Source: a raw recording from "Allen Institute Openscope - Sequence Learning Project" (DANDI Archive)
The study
Head-fixed mice on a running wheel passively watch three 2 s greyscale natural movie clips (A, B, C) during two-photon imaging of visual cortical areas. Random-order sessions come before and after training with the fixed order A-B-C. The study asks whether neurons come to predict a learned sequence, and whether this is common to several areas.

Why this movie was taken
It is one excerpt of many, not chosen for its content, from a random-order session about 4 min in, after 2 training sessions. Awake female mouse 677038, 109 days old, Cux2-CreERT2;Camk2a-tTA;Ai93(TITL-GCaMP6f); lateromedial visual cortex (LM), 259 µm deep. GCaMP6f in upper-layer excitatory neurons brightens when a cell fires. Left: fluorescence, fixed contrast. Right: dF/F against each pixel's median in this clip, 0% black to +46% white; flickering speckle is noise. Single plane, 1.21 µm pixels, 142 frames over 59.26 s, each averaging 4 raw frames (about 0.4 s), motion-corrected, smoothed; brief events are blurred. Running speed 0 throughout. Onsets (s): grey -1.2, 4.8, 8.8, 18.8, 32.8, 34.8, 46.8, 54.8; A 0.8, 2.8, 24.8, 38.8, 40.8, 58.8; B 6.8, 10.8, 12.8, 16.8, 22.8, 30.8, 36.8, 42.8, 44.8, 48.8; C 14.8, 20.8, 26.8, 28.8, 50.8, 52.8, 56.8.

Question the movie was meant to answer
Which cells, if any, change in fluorescence, when, and is there any relation to the clips or grey screen?

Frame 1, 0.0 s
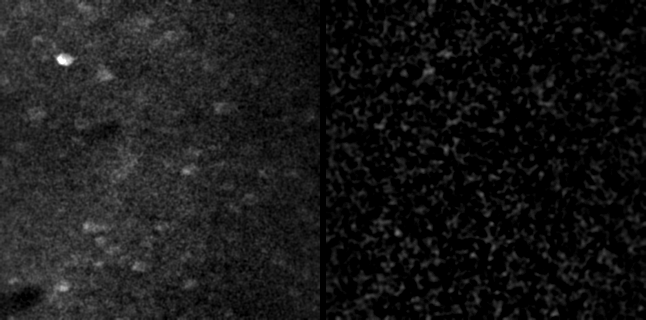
The tissue is a thin plane of lateromedial visual cortex, 259 µm down, where Cux2-lineage excitatory neurons carry GCaMP6f. When one of these cells spikes, calcium enters through voltage-gated channels, binds the sensor and brightens the soma. The signal then decays over some hundreds of milliseconds, so each frame reports a blurred sum of recent firing. LM receives much of its drive from primary visual cortex, and in other work its upper-layer cells respond sparsely and selectively to natural movies. Here the clips come in random order after two A-B-C training sessions, so the excerpt can show whether cells follow a particular clip, its onset or grey, but one minute offers few repeats for testing prediction.

The mouse is stationary and has been viewing grey for 1.2 s. The network looks quiet: a scatter of faint somata sits in dim neuropil, and dark gaps are probably blood vessels, which lack sensor. One soma is far brighter than its neighbours yet shows no clear dF/F rise, so it has a high baseline, perhaps from heavy expression or sustained calcium, rather than a new burst. Its dimmer neighbour may be slightly above its median; the other weak dF/F spots cannot be told from noise.

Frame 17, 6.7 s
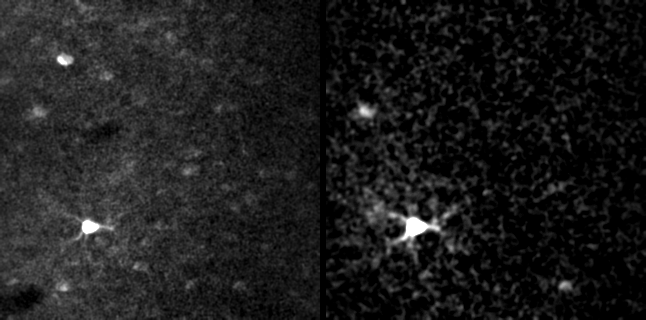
One Cux2-lineage neuron fires a strong burst in two steps while the mouse views grey. Its soma was dim through both A clips, brightened at 5.5 s, about 0.7 s after grey began, with thin processes already faintly visible, sank by 5.9 s, then climbed from 6.3 s to exceed the display range at 6.7 s. A short volley therefore probably came before the main burst. Its proximal dendrites light up fully at 6.7 s, probably because backpropagating spikes opened dendritic calcium channels. The radiating processes suggest a pyramidal cell. The haze around it may be its own out-of-focus dendrites or local neuropil activity.

Two distant somata rise more weakly, one from 6.3 s, the other at 6.7 s. Earlier, a soma near the large vessel fired briefly 1.0 s into the second A (3.8 s). The high-baseline soma stays steady.

The burst started in grey, before B at 6.8 s, so B did not trigger it. An offset response to A, spontaneous firing or expectation could all explain it. Diffuse dF/F sank 3 to 4% late in each A but stayed near its median in grey, from neuropil activity or perhaps screen light leak.

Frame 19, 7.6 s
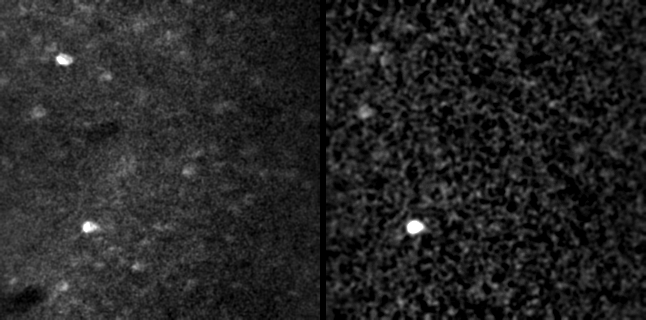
The bursting neuron has probably stopped firing or slowed sharply, and calcium is now clearing from it. Its dendrites and the surrounding haze have largely faded by 7.1 s, while the soma shrinks and dims in raw fluorescence through 7.6 s but still exceeds the dF/F display limit. Thin dendrites generally clear calcium faster than somata because they have more membrane, with its pumps, per unit volume. The haze fading with them fits out-of-focus dendrites of this cell, though brief neuropil activity remains possible.

The fall coincides with the start of B at 6.8 s, so B may have suppressed the cell, or the burst may simply have ended; one trial cannot separate these. The two weaker somata also fall by 7.1 s. One is faintly raised again at 7.6 s, too little to call a response to B.

Diffuse dF/F is higher now, during B, than late in grey, so the earlier contrast between A and grey does not generalise to clips versus grey.

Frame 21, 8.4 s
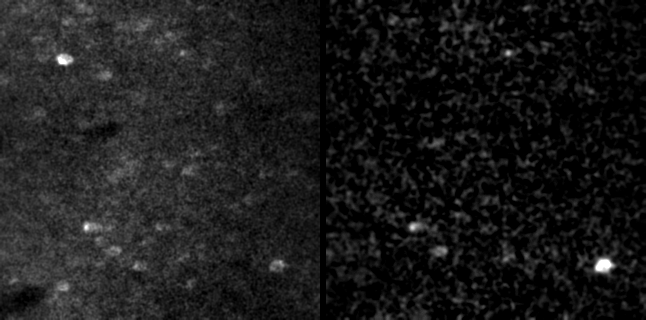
Two more Cux2-lineage neurons fire briefly and in turn while B plays. One, far from the earlier burster, is bright only at 8.0 s, about 1.2 s into the clip, and is nearly back to its median by 8.4 s, so it probably fired only a few spikes. The second is silent at 8.0 s and exceeds the dF/F limit at 8.4 s, about 1.6 s into B. Such staggered, sparse firing would fit cells tuned to different moments of the movie, but spontaneous spikes would look the same. B repeats at 10.8 and 12.8 s, so firing at matching delays would favour tuning.

The earlier burster has lost most of its calcium by 8.4 s, and a nearby soma is weakly raised. The high-baseline soma stays bright, arguing against a large focus shift. Diffuse dF/F falls within B, so its level does not simply mark the clip's presence; neuropil activity or screen light could vary with the movie's content.

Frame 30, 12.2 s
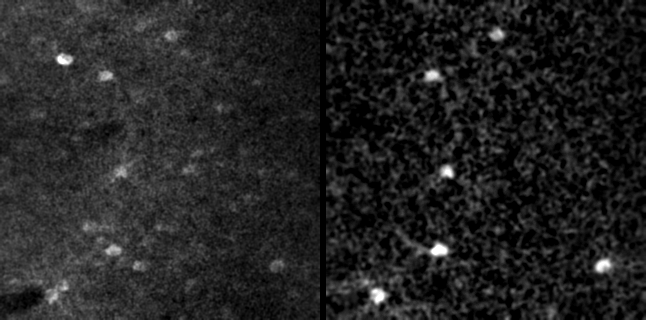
One LM neuron fires again at nearly the same point in B. The soma that lit up 1.6 s into the first B is quiet through grey and at 11.8 s, then bright again at 12.2 s, 1.4 s into the second. This is the first sign of tuning to a moment within the clip, though two trials could still coincide by chance.

At least five other somata rise with it after 11.8 s, one with a proximal dendrite visible. That cell was only weakly raised at 8.4 s, and the rest showed no clear rise then. A shared visual drive or a spontaneous population event could recruit them together; B's next run should show strong firing near 14.2 to 14.4 s if the drive is visual.

From 9.2 to 10.1 s in grey, no soma fires strongly. The earlier burster does not repeat, which weakens a simple grey-onset response but leaves an A-specific offset possible. A different soma with a visible process is active at 10.9 s, probably too soon after B's onset to be driven by it.

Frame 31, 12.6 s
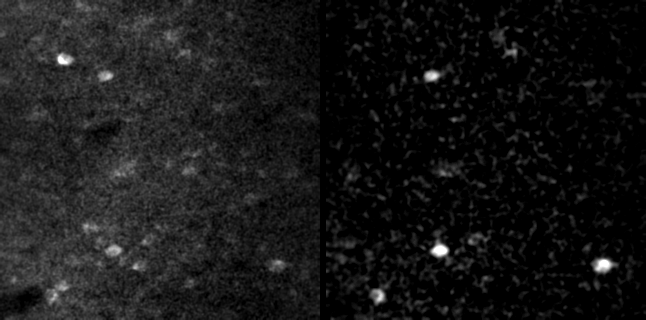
The neurons recruited together late in B are now going separate ways. Two of the six have lost most of their calcium by 12.6 s, 1.8 s into the clip. GCaMP6f can clear a small transient in a few hundred milliseconds, so these cells probably fired only briefly. A third has dimmed partway. Two others still exceed the dF/F limit, and the neighbour of the high-baseline soma remains bright; these either kept firing or loaded more calcium. The cell with the visible dendrite keeps a saturated soma while that dendrite fades, as in the earlier burster, consistent with faster dendritic clearance. The steady high-baseline soma argues against a large focus shift. One extra soma may be faintly raised, too weakly to call.

Diffuse dF/F also falls, as it did late in the first B. That repeat suggests a link to the clip's content, through neuropil activity or screen light. It does not show that the somatic firing is visually driven; the B starting at 12.8 s will test that.

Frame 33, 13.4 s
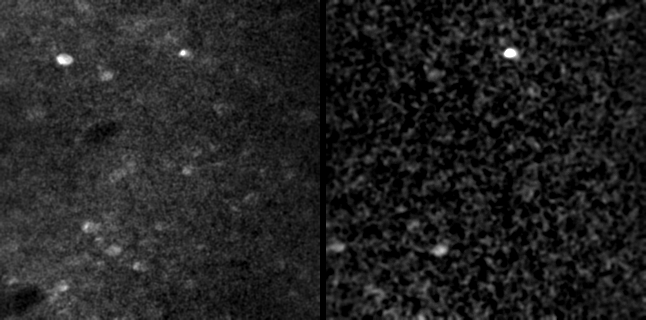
The late-B group is going quiet while a different Cux2-lineage neuron takes over as the third B starts. The soma that was too faint to call at 12.6 s is clearly bright at 13.0 s and exceeds the dF/F limit by 13.4 s, so it was probably already starting to fire then and calcium kept building. Because that faint rise precedes B's onset, the third B did not start its activity. The same soma was weakly raised late in the first B as well, at 8.4 s, so a preference for the end of B, prolonged here by further spikes, is possible. Spontaneous firing, or a response to B following B, against the trained order, remain alternatives.

Of the two cells saturated at 12.6 s, one is nearly at its median by 13.0 s, while the other fades more slowly and is still raised at 13.4 s, perhaps through a larger calcium load or a few later spikes. A weak soma at the field's edge appears only at 13.4 s.

Diffuse dF/F rises again about 0.6 s into B, resembling its level 0.8 s into the first B and strengthening the link to clip content.

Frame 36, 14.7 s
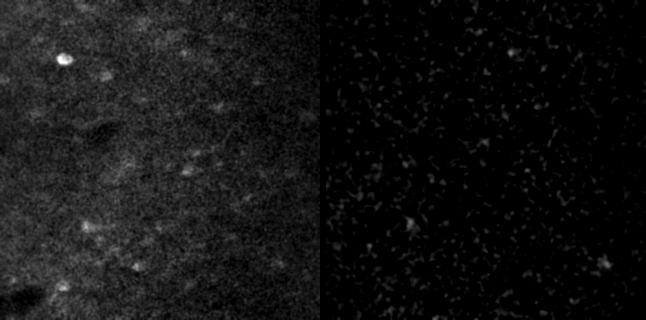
The late-B group fails to reassemble in the third B, but one of its members fires on time again. At 14.3 s, 1.5 s into the clip, the only fresh strong firing comes from a soma near the field's edge, which has largely faded by 14.7 s. It lies at the position of the cell that fired 1.6 s into the first B and 1.4 to 1.8 s into the second, so this neuron has now repeated in three of three runs, as tuning to a moment late in B would predict. The neighbour of the high-baseline soma, prominent at 12.2 s, stays near its median. A reliable visual drive to the whole group is therefore unlikely; a spontaneous population event, or adaptation to back-to-back B, could have added the other cells.

Two other somata rise modestly at 13.9 s and soon fade, as sparse brief firing would; one is the earlier burster. The neuron saturated at 13.4 s dims stepwise, nearing its median by 14.7 s, so its burst has ended and calcium is clearing.

Diffuse dF/F collapses across the field at 14.7 s, the third fall late in B. Its uniformity suggests screen light as much as neuropil, and may exaggerate the somatic dimming.

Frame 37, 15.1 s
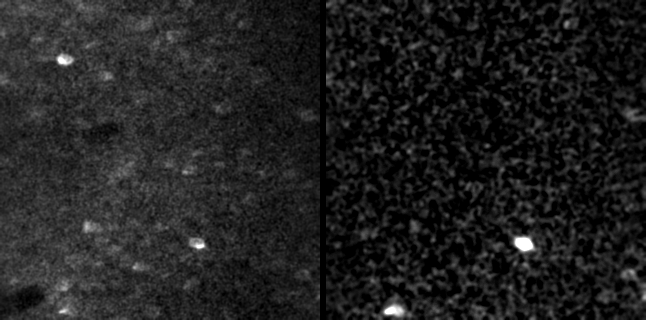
Two Cux2-lineage neurons fire abruptly as the network passes from B into C. One, silent at 14.7 s, is far above the dF/F limit at 15.1 s and rivals the high-baseline soma in raw fluorescence. Such a jump in one averaged frame suggests a rapid burst. The other, at the field's edge, is also strongly raised. Only a few other somata are faintly raised, so recruitment stays sparse.

C began at 14.8 s, leaving enough time for an onset response, but late-B or spontaneous spikes in the averaging window remain possible. B to C also follows the trained order. If C itself drives these cells, they should fire near 21.1 s, after grey; if the preceding B matters, they should favour 51.1 s, after the next B-to-C switch.

Diffuse dF/F recovers across the field, again suggesting screen light or neuropil, but this small shift cannot explain such localized somatic rises.

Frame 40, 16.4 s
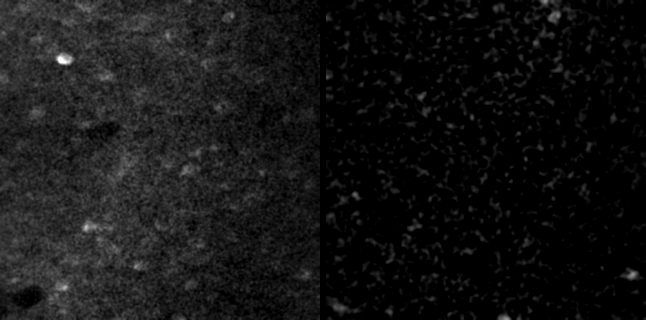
The two neurons that fired at the B-to-C switch have stopped or slowed sharply, and the sensor is losing calcium. The stronger one shrinks and dims stepwise from 15.1 s, reaching about its median by 16.4 s. That decay fits one short burst near C's onset rather than sustained firing through the clip.

Other cells take over during C. A soma near the field's edge, only faint at 15.1 s, brightens strongly at 15.6 to 16.0 s, then fades. A mid-field soma rises weakly at 15.6 s as a partial ring, as expected when GCaMP6f is excluded from the nucleus, and is gone by 16.0 s. This staggered firing would fit tuning to different moments in C or unrelated spontaneous spikes; the C starting at 20.8 s is the first test.

Diffuse dF/F also drops by 16.4 s, 1.6 s into C, so a late fall is not unique to B. It may exaggerate the final dimming, but two somata are weakly raised despite it.

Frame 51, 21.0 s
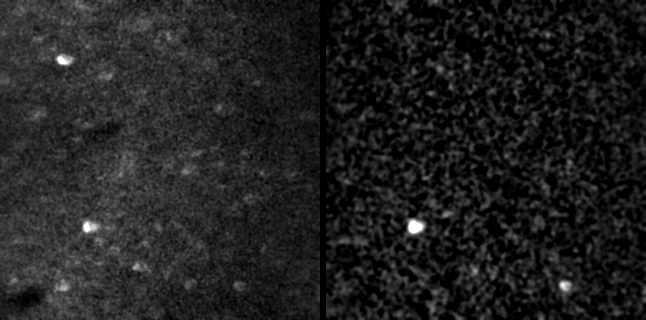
One Cux2-lineage neuron dominates the fourth B, while the late-B group stays largely silent. The neuron was quiet at 16.4 s, late in C, then beyond the dF/F limit at 16.8 s with its dendrites lit, just as C gives way to B. The averaged frame cannot place the first spikes in one clip or the other. Its dendrites fade by 17.2 s and its soma decays through 18.5 s, leaving a weak rise in grey, a long tail that suggests a large calcium load. It also fired more weakly around the second B's onset, having begun to rise in grey. One other soma rises modestly at 18.5 s. The late-B cell of the first three runs does not fire here, so its tuning is not fully reliable.

Grey brings only weak, scattered rises. Then, at 21.0 s, 0.2 s after C begins, one soma exceeds the dF/F limit and another rises less. They are not the pair from the first C onset: the strong one is the first grey's burster and the weaker one a companion that rose with it at 6.7 s. Neither 15.1 s cell repeats strongly, so a reliable C-onset response is not supported.

Diffuse dF/F falls late in B again but changes by less than about 1% between 19.3 and 20.2 s in grey.

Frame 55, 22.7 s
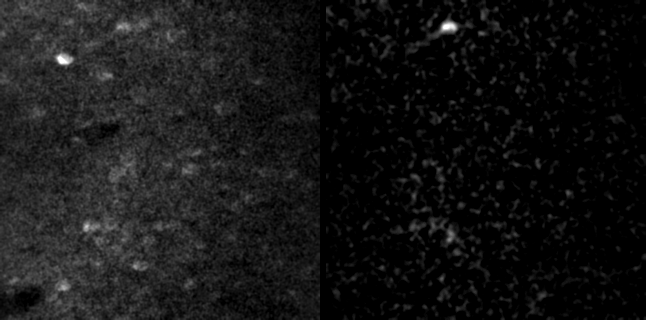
The neuron that fired at C's onset is clearing its calcium while other cells take brief turns. Its soma stays above the dF/F limit through 21.9 s, then falls to a weak residue at 22.3 s and nearer its median by 22.7 s. The plateau is about as long as its tail after the first grey, where the same cell bursts around 6.7 s, consistent with one strong burst and perhaps a few later spikes. Having fired in grey and now in C, this neuron is not selective for grey. Its weaker companion is already gone at 21.4 s.

The high-baseline soma's neighbour, active late in B at 12.2 s, rises only at 21.9 s, so its firing is not exclusive to B. The strong cell of the first C onset is only weakly raised at 21.4 to 21.9 s, and no edge soma fires strongly 0.6 to 1.1 s into this C, which weakens reliable clip-locked firing for both.

At 22.7 s, another soma brightens strongly with a process, probably a dendrite. A faint rise at 22.3 s suggests it began before B at 22.8 s. Diffuse dF/F falls late in C again, strengthening its link to clip timing.

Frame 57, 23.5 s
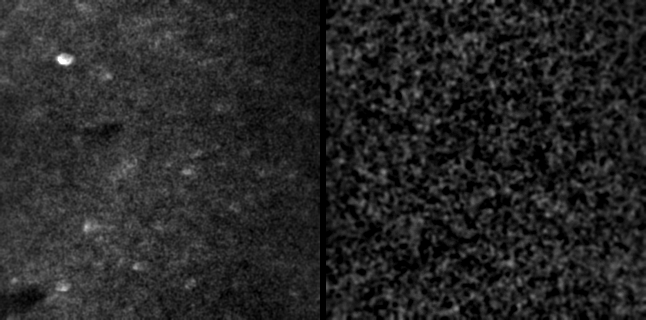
The LM network starts its fifth B with no clear somatic firing. The soma that brightened just before the clip is back near its median by 23.1 s, and its process has faded too. Loss within one averaged frame fits a small calcium load from a few spikes, unlike the longer tails of the earlier bursts, though a slight focus shift could have sharpened the drop. Because the rise came before B and did not continue into it, B is unlikely to have driven this cell.

No other soma stands out at 23.1 or 23.5 s, about 0.3 and 0.7 s into B. The neurons that were strong at these delays in the third and fourth B runs therefore look spontaneous or dependent on context, rather than reliably tuned to B's opening.

Diffuse dF/F instead climbs across the field over both frames, as it did early in the first and third B. Its repeated timing supports a link to clip content, but a rise this uniform could be screen light as easily as neuropil.

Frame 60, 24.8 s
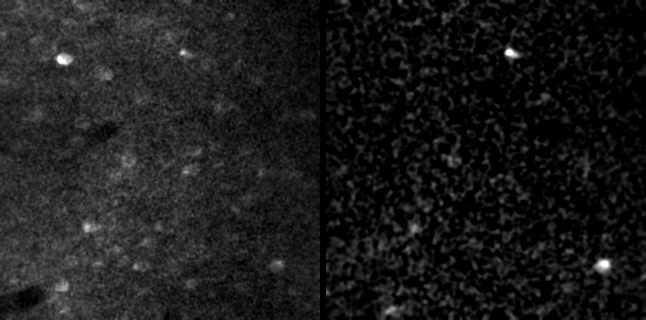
Late in the fifth B, two Cux2-lineage neurons fire out of an otherwise quiet network, and both have been active near this moment of B before. One, near the field's edge, lies where a cell fired 1.4 to 1.8 s into each of the first three B runs. It is faintly raised at 24.0 s as a partial ring, as expected from nucleus-excluded GCaMP6f, exceeds the dF/F limit by 24.4 s, 1.6 s into the clip, then shrinks slightly by 24.8 s, so it probably fired a few spikes, then a burst that has ended or slowed. The other, distant, appears abruptly at 24.4 s and stays bright at 24.8 s, through continued firing or a larger calcium load. Its position is that of the soma raised weakly late in the first two B runs and strongly at 13.4 s.

The edge cell has now fired at the same point of four of five B runs, missing the fourth, and in no other clip so far. Tuning to that moment is the better reading for this cell, with a response that can fail. The large 12.2 s group does not return.

Both cells brighten while diffuse dF/F falls late in B again, so screen light cannot explain them. A only begins at 24.8 s, too late to have started either.

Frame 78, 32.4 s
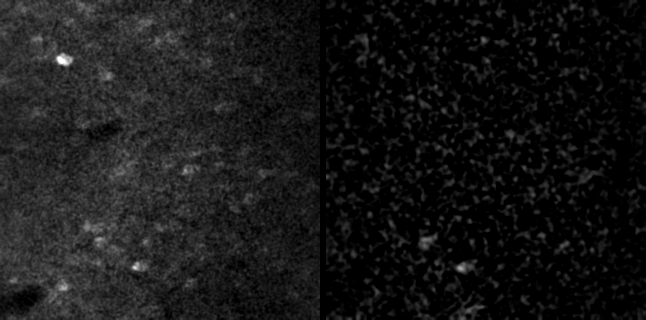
Most of the firing now falls in two consecutive C runs, and several Cux2-lineage neurons active in the first return more weakly in the second. After B, a few somata rise modestly 0.4 s into A, one as a ring, and both late-B cells are near their medians by 26.1 s. One edge soma starts at 26.5 s, still in A, and saturates as C begins; a second edge soma joins it by 27.3 s. Late in that C, at 28.2 s, another soma fires, and at 28.6 s one near the edge dominates. That last cell fires again, less strongly, 1.5 s into the next C, and both earlier edge somata are weakly raised there too. Different moments of C may therefore recruit different cells, although residual excitability after the first run could also explain the repeats.

New cells join the second C: two fire strongly at 29.4 s, and one of them peaks at 29.8 s with an adjoining weaker patch, perhaps a dendrite or neighbour. The strong cell of the first C onset is weakly raised from 29.0 s into the following B.

At 32.4 s, 1.6 s into B, two somata are modestly raised but the late-B cell is silent, a second miss. Diffuse dF/F is again lowest late in A and C, still screen light or neuropil.

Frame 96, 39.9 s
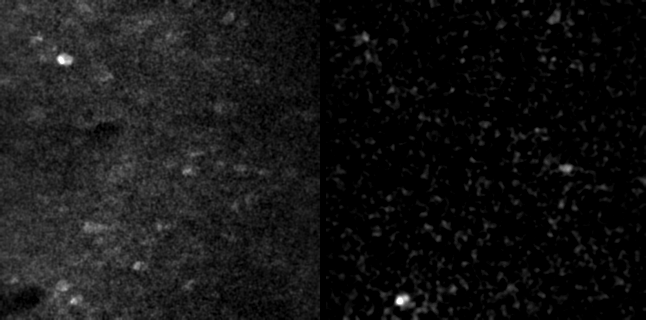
The LM network stays sparse through four seconds of grey, then different Cux2-lineage neurons fire late in B and in the following A. One soma brightens at 32.8 s, at the turn from B to grey. After that, scattered cells and short processes, one near the high-baseline soma, rise only modestly, and the first grey's burster reaches only a weak rise at 36.1 s. Grey onset or duration alone therefore does not evoke a strong burst.

No soma stands out 0.6 s into B, while diffuse dF/F climbs across the whole field, as in earlier B runs. At 38.7 s one soma exceeds the dF/F limit and stays bright into A. The late-B edge cell is also raised, weakly, from 38.2 s, 1.4 s into the clip, and a third soma rises modestly. The edge cell's weak return at its usual moment gives its B tuning some further support, with a much smaller response.

At 39.9 s, 1.1 s into A, these cells are near their medians. A neuron near the large vessel fires strongly, at the position of the cell that fired 1.0 s into the second A, a matching delay. Another rises modestly, far from the earlier burster. The A runs at 0.8 and 24.8 s show no comparable response, so any A tuning is unreliable.

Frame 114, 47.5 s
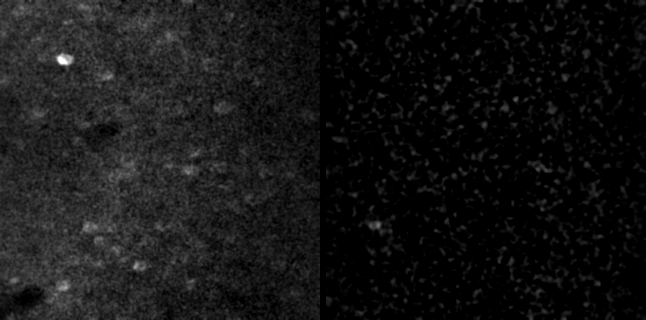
The neuron near the large vessel does not clearly repeat its A firing. It gains at most a weak rise at 42.0 s, 1.2 s into the next A, so it has fired strongly in two of five A runs. Another soma is briefly bright with a process as that A begins, at 40.8 s, too early to assign to it. At 42.4 s a lower-field soma rises with surrounding haze, perhaps its dendrites. A soma on the other side of the high-baseline cell from the neighbour seen at 12.2 and 21.9 s also rises; it was weakly raised late in the previous A and at the end of the second of the paired C runs, so it is not selective for one clip. The earlier neighbour itself stays quiet.

Two consecutive B runs follow. In the first, one soma fires strongly at 44.1 s, 1.3 s into the clip, and fades after 44.6 s; it was weakly raised at a similar point of the third B. The late-B edge cell stays silent in both runs, and no soma is strong in the second, so late-B firing has become unreliable. At 47.5 s, 0.7 s into grey, one soma rises only weakly, away from the first grey's burster.

Diffuse dF/F peaks 0.9 s into the first of these B runs without matching somatic bursts, again fitting screen light or neuropil.

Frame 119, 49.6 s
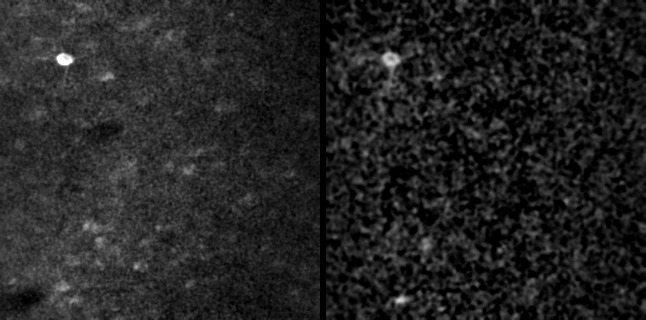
The high-baseline neuron, steady in every earlier note, now appears to fire. At 49.6 s, 0.8 s into B, its soma rises by about 23% dF/F as a ring, as expected when the nucleus holds less sensor, and a thin process, probably a dendrite, becomes visible beside it. Its baseline therefore leaves room for calcium responses, which argues against a filled, unresponsive cell, although a small focus shift could contribute. It showed no such rise at this point of the earlier B runs, so reliable tuning is unlikely.

Before B, a different soma at the field's edge exceeds the dF/F limit at 47.9 and 48.3 s, 1.1 to 1.5 s into grey, then fades sharply by 48.8 s, a burst without a clip. Two other somata rise modestly at 48.8 s, too close to B's onset to assign to it, and soon fade. At 49.6 s the neuron near the large vessel, which has fired 1.0 to 1.1 s into two A runs, also rises, so it is not exclusive to A.

Diffuse dF/F climbs early in B again, but cannot explain such localized rises.

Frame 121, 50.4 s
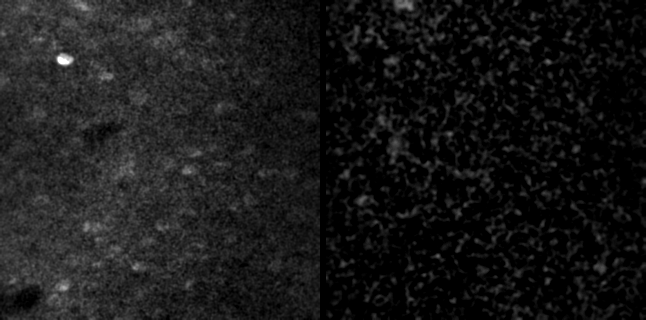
The high-baseline neuron's event is ending. Its dendrite fades by 50.0 s and its soma by 50.4 s, to near its median, consistent with a short burst whose calcium clears faster from thin processes. The dF/F ring becomes a fainter, filled disc at 50.0 s. With little sensor in the nucleus, out-of-focus cytoplasm or a slight focus shift could fill the ring, and slow entry of calcium into the nucleus is a weaker possibility.

The soma near the large vessel, active at 49.6 s, is already gone at 50.0 s, so it probably fired only a few spikes. At 50.4 s, 1.6 s into B, a soma at the opposite edge rises modestly and a few patches are faintly raised, but none fires strongly. The late-B edge cell is near its median again, so after firing strongly late in four of the first five B runs it has been weak or silent in the next five. Adaptation or a change of state could lower its response, and so could chance.

Diffuse dF/F falls late in B once more, which may exaggerate the somatic dimming. C at 50.8 s will test the earlier B-to-C response.

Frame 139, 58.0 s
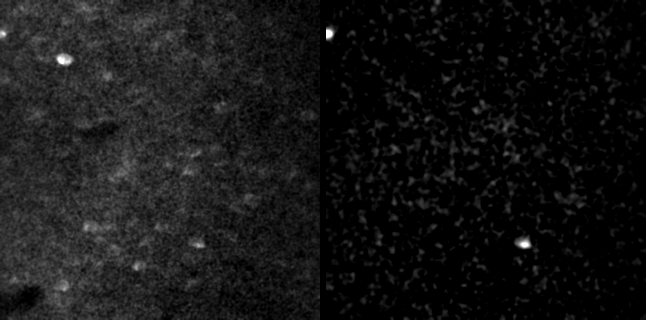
One Cux2-lineage neuron gives the excerpt's best evidence for a response linked to clip C, and it is the strong cell of the first C onset. Silent at 50.4 s, late in B, its soma saturates by 51.3 s, 0.5 s into C, with dendrites visible, so the B-to-C switch of 15.1 s has repeated. Its calcium declines into the next C, then rises again at 54.2 s, 1.4 s in, which implies renewed firing. A weak tail with a small rise at 55.5 s fades in grey to its median by 56.7 s. It fires again from 57.2 s, 0.4 s into the third C. That run follows grey, so a preceding B is not required. The cell was only weakly raised in the C runs at 20.8 and 28.8 s and barely at 26.8 s, and not strongly in A or B, so its preference for C is clear but its response varies.

Other cells join. At 50.9 s two somata are strong as C begins, and another fires with it at 51.3 s. The late-C edge cell of 28.6 s fires again at 52.5 s, 1.7 s in. Another soma saturates at 54.6 s, late in the second C. Both edge somata active after 26.9 s return in the third. A different neuron bursts 0.7 s into grey at 55.5 s, and its calcium is gone 1.2 s later; an offset response or spontaneous firing could explain it.

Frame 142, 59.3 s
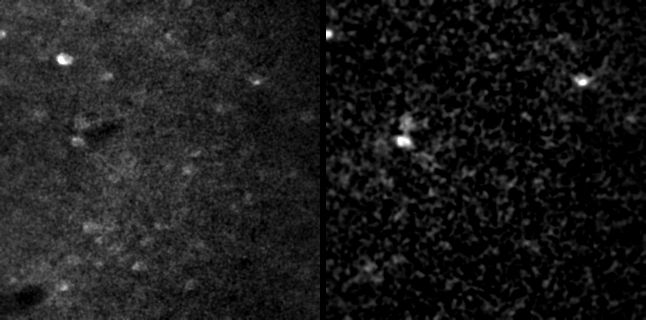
The C-linked neuron falls silent as C gives way to A, while other Cux2-lineage cells take over. Its soma is only weakly raised at 58.4 s and close to its median by 58.8 s, so its last burst was short. It stays quiet 0.5 s into A, which keeps a C preference. The edge soma active alongside it also fades, but is strong again at 59.3 s. That cell had also started firing late in A at 26.5 s, so it leans toward C without being selective for it.

Two other somata are bright at 59.3 s. One, beside the mid-field vessel, has a hazy neighbouring patch, perhaps a dendrite or another cell. It was already faintly raised at 58.4 s, so A may not have started its activity. The distant one appears abruptly, as an A-onset response or spontaneous firing might.

Diffuse dF/F again dips late in C. Over this minute, sparse firing continues through clips and grey; a few cells return at similar moments of C and one late in B, but nothing establishes sequence prediction.

